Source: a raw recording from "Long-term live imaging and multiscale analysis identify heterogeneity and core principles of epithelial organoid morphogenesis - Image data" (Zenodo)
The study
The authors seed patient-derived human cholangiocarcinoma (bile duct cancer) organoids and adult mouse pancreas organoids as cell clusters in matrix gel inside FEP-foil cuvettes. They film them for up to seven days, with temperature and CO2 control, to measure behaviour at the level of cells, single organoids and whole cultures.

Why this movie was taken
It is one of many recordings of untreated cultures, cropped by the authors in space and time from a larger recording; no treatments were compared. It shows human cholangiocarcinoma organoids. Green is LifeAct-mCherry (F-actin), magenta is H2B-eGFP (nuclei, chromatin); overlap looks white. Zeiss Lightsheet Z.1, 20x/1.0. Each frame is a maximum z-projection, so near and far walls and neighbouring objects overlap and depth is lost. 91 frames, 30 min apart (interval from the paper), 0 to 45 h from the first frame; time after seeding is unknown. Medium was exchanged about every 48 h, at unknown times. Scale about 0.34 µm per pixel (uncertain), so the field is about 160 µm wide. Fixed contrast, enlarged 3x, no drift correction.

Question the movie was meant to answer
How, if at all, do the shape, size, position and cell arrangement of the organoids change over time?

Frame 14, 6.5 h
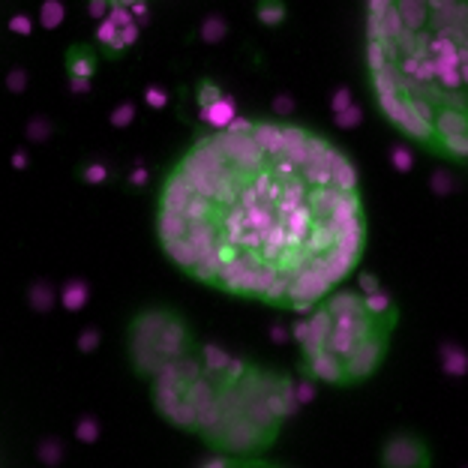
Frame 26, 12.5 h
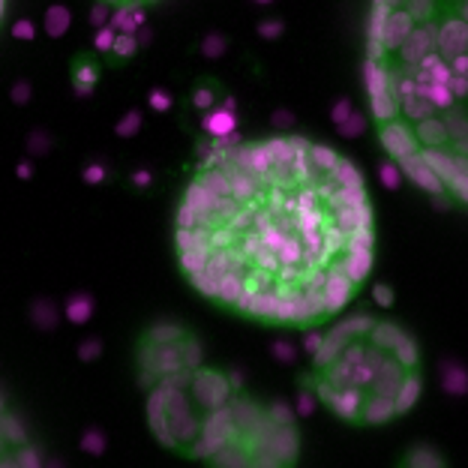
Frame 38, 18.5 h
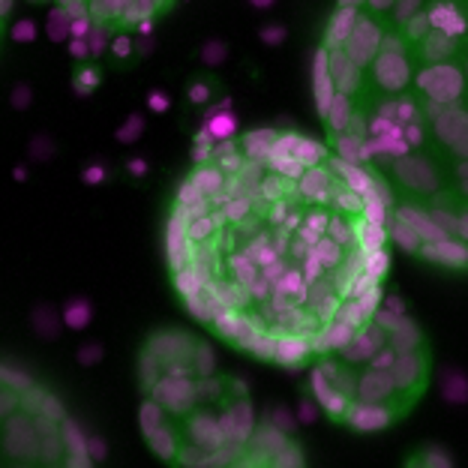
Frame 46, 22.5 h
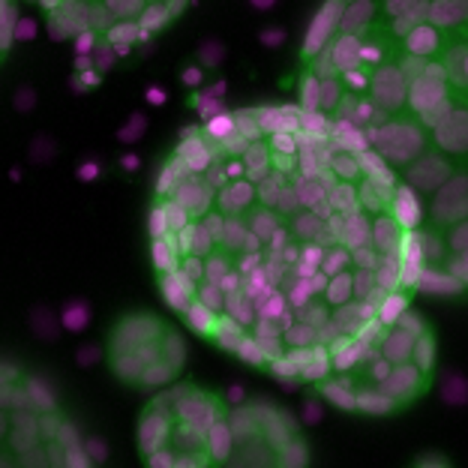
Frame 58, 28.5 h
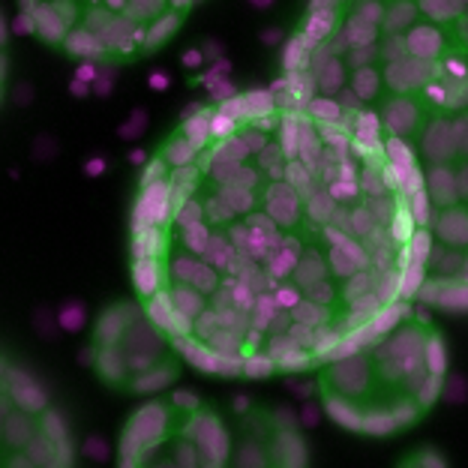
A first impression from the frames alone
The lumen opens abruptly, with the inner ring expanding far more than the outer contour. Frames: between 16.5 and 18.0 h the inner LifeAct ring widens by roughly half, read by eye from the sheets, while the outer diameter rises by only about a tenth or less. The ragged ring becomes a taut line. If both contours were spheres bounding the wall, the wall would seem to lose tissue volume within 1.5 h. Inference: fluid was probably already held in folds or small cavities between the cells, and the apical surface unfolded or small cavities merged, so steady secretion alone is not a sufficient account. The notes credit secretion for the inflation without separating this step.

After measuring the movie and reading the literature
Filling organoid's inner border outruns its outer border
As one bile duct cancer organoid fills, its inner border moves outward much faster than its outer border, which can be explained by a thick wall stretching thinner around a growing cavity, with no clear sign that wall tissue is lost.

Whether wall volume is truly conserved, and whether separate cavities merge, needs z-stacks and was not tested. What follows is from projections.

The central organoid is a thick-walled ball of cells around a small lumen lined by ragged apical F-actin. Between 16.5 and 18 h the lining becomes a taut ring much nearer the outside, as the reader saw. The projection exaggerates this: two apical outlines are visible in frames 34-38, and reading one before and the other after gives +65%. Tracking one outline gives +32%, against +7.6% for the outer radius; 12 of 18 tracker settings give 32-36%, the 6 tightest 16 or 24%. The rise begins near frame 29, is fastest in frames 35-37, and has no jump.

The reader argued that the wall seems to lose tissue, so fluid was probably stored between cells. The shell estimate changes by -7 to +7% over frames 34-37 across settings. A thick wall of fixed volume must thin as its cavity grows, so the inner contour has to outrun the outer. With a wall of 3.35 million cubic pixels, the outer radius predicts the inner to within 3 px in frames 34-39.

Several results go against a neat account. That prediction misses by 6-7.5 px at frames 26, 30 and 32. The wall estimate falls 14% from frame 32 to 40. A synthetic folded lumen with conserved wall gives a similar fall, so folding bias may explain it, but the same control shows that a planted 20% loss reads as only -9% in frames 34-37. Over frames 34-39 it reads -23%, a conserved wall -11%, and the movie -7%. A large loss is thus unlikely; losses under 10-15% are unresolved.

Outer volume rises from 4.35 to 5.42 million in frames 34-37 and continues, which redistribution of internal fluid alone would not give if depth follows the round outline. Influx is inferred; secretion was not measured. Release from folds or a small left compartment may add to it.

Two of three other movies show such openings, hCCAO_02 with folded apical actin smoothing; hCCAO_04 begins inflated. Net wall loss appears in neither, but constancy does not either: the estimate rises 21-24%.

The source paper describes lumen formation and expansion and assumes osmotic secretion. Nearest is PMC8460836, where irregular MDCK lumens round up with size. Only the measurements here are new. The opening is real, its likely cause ordinary.

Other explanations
1) Release of fluid already held in folds or small cavities as the main cause: about 10%. For: ragged, spiked apical line; possible small left compartment with an actin-lined edge in frames 24-31, gone as frames 34-38 open; wall estimate 14% lower at frame 40 than 32. Against: redistribution alone would not enlarge the organoid, but outer volume rises from 4.35 to 5.42e6 px3 in frames 34-37 and continues (assumes depth follows the outline). A contribution on top of influx is possible (about 35%) and undecidable in projection.
2) Contour switching in the projection: contributes to the by-eye jump (+65% against +32%), but cannot explain the real widening.
3) Real wall loss, e.g. shed cells: about 5% for 20% or more; losses under about 10-15% are not resolved. Bright condensed nuclei are in the lumen already before frame 34.
4) Drift, focus, bleaching or splice: below 3%.
5) Change of shape along depth: about 10% as a contributor; in-plane outline is round, z is unseen.

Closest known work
Nearest: PMC8460836 (opened by passages). Same: LifeAct-labelled spheroids in gel whose irregular small lumens abruptly become more spherical above a size, set by pressure and preferred apical area. Differs: MDCK kidney cells, drug tests. PMC12238380 (opened by passages): several lumens fuse to one, mainly by luminal pressure in MDCK and pancreatic spheres. PMC11269295 (opened by passages): pancreatic cancer organoids; microlumen nucleation, swelling by fluid intake and fusion, or death-made cavities. PMC12807866 (opened by passages): pressure and proliferation set spherical versus complex lumens. PMC7903752 (source, opened by passages): lumen formation and expansion. Left as new: only these measurements in hCCAO movies; no new mechanism.

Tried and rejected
Strongest-ridge tracking switches lines at frames 35-36. Forward tracking from frame 22 stays on the receding inner ridge and later drifts in the lumen (wall 3.81, 4.42, 6.34e6 at frames 34, 37, 44). The 6 px thickness prior forces too large a radius before opening (58.4 or 51.6 px at frame 26, against 44-46 with looser priors). Wall volumes after about frame 49 rise to about 5e6 where neighbours overlap; not used. My earlier claim that a loss above 20% should have shown rested on smooth shells only; the folded control shows it would be under-read (-9%) in frames 34-37, so it is narrowed. My earlier 'predicted within 3 px' holds for frames 34-39 only.

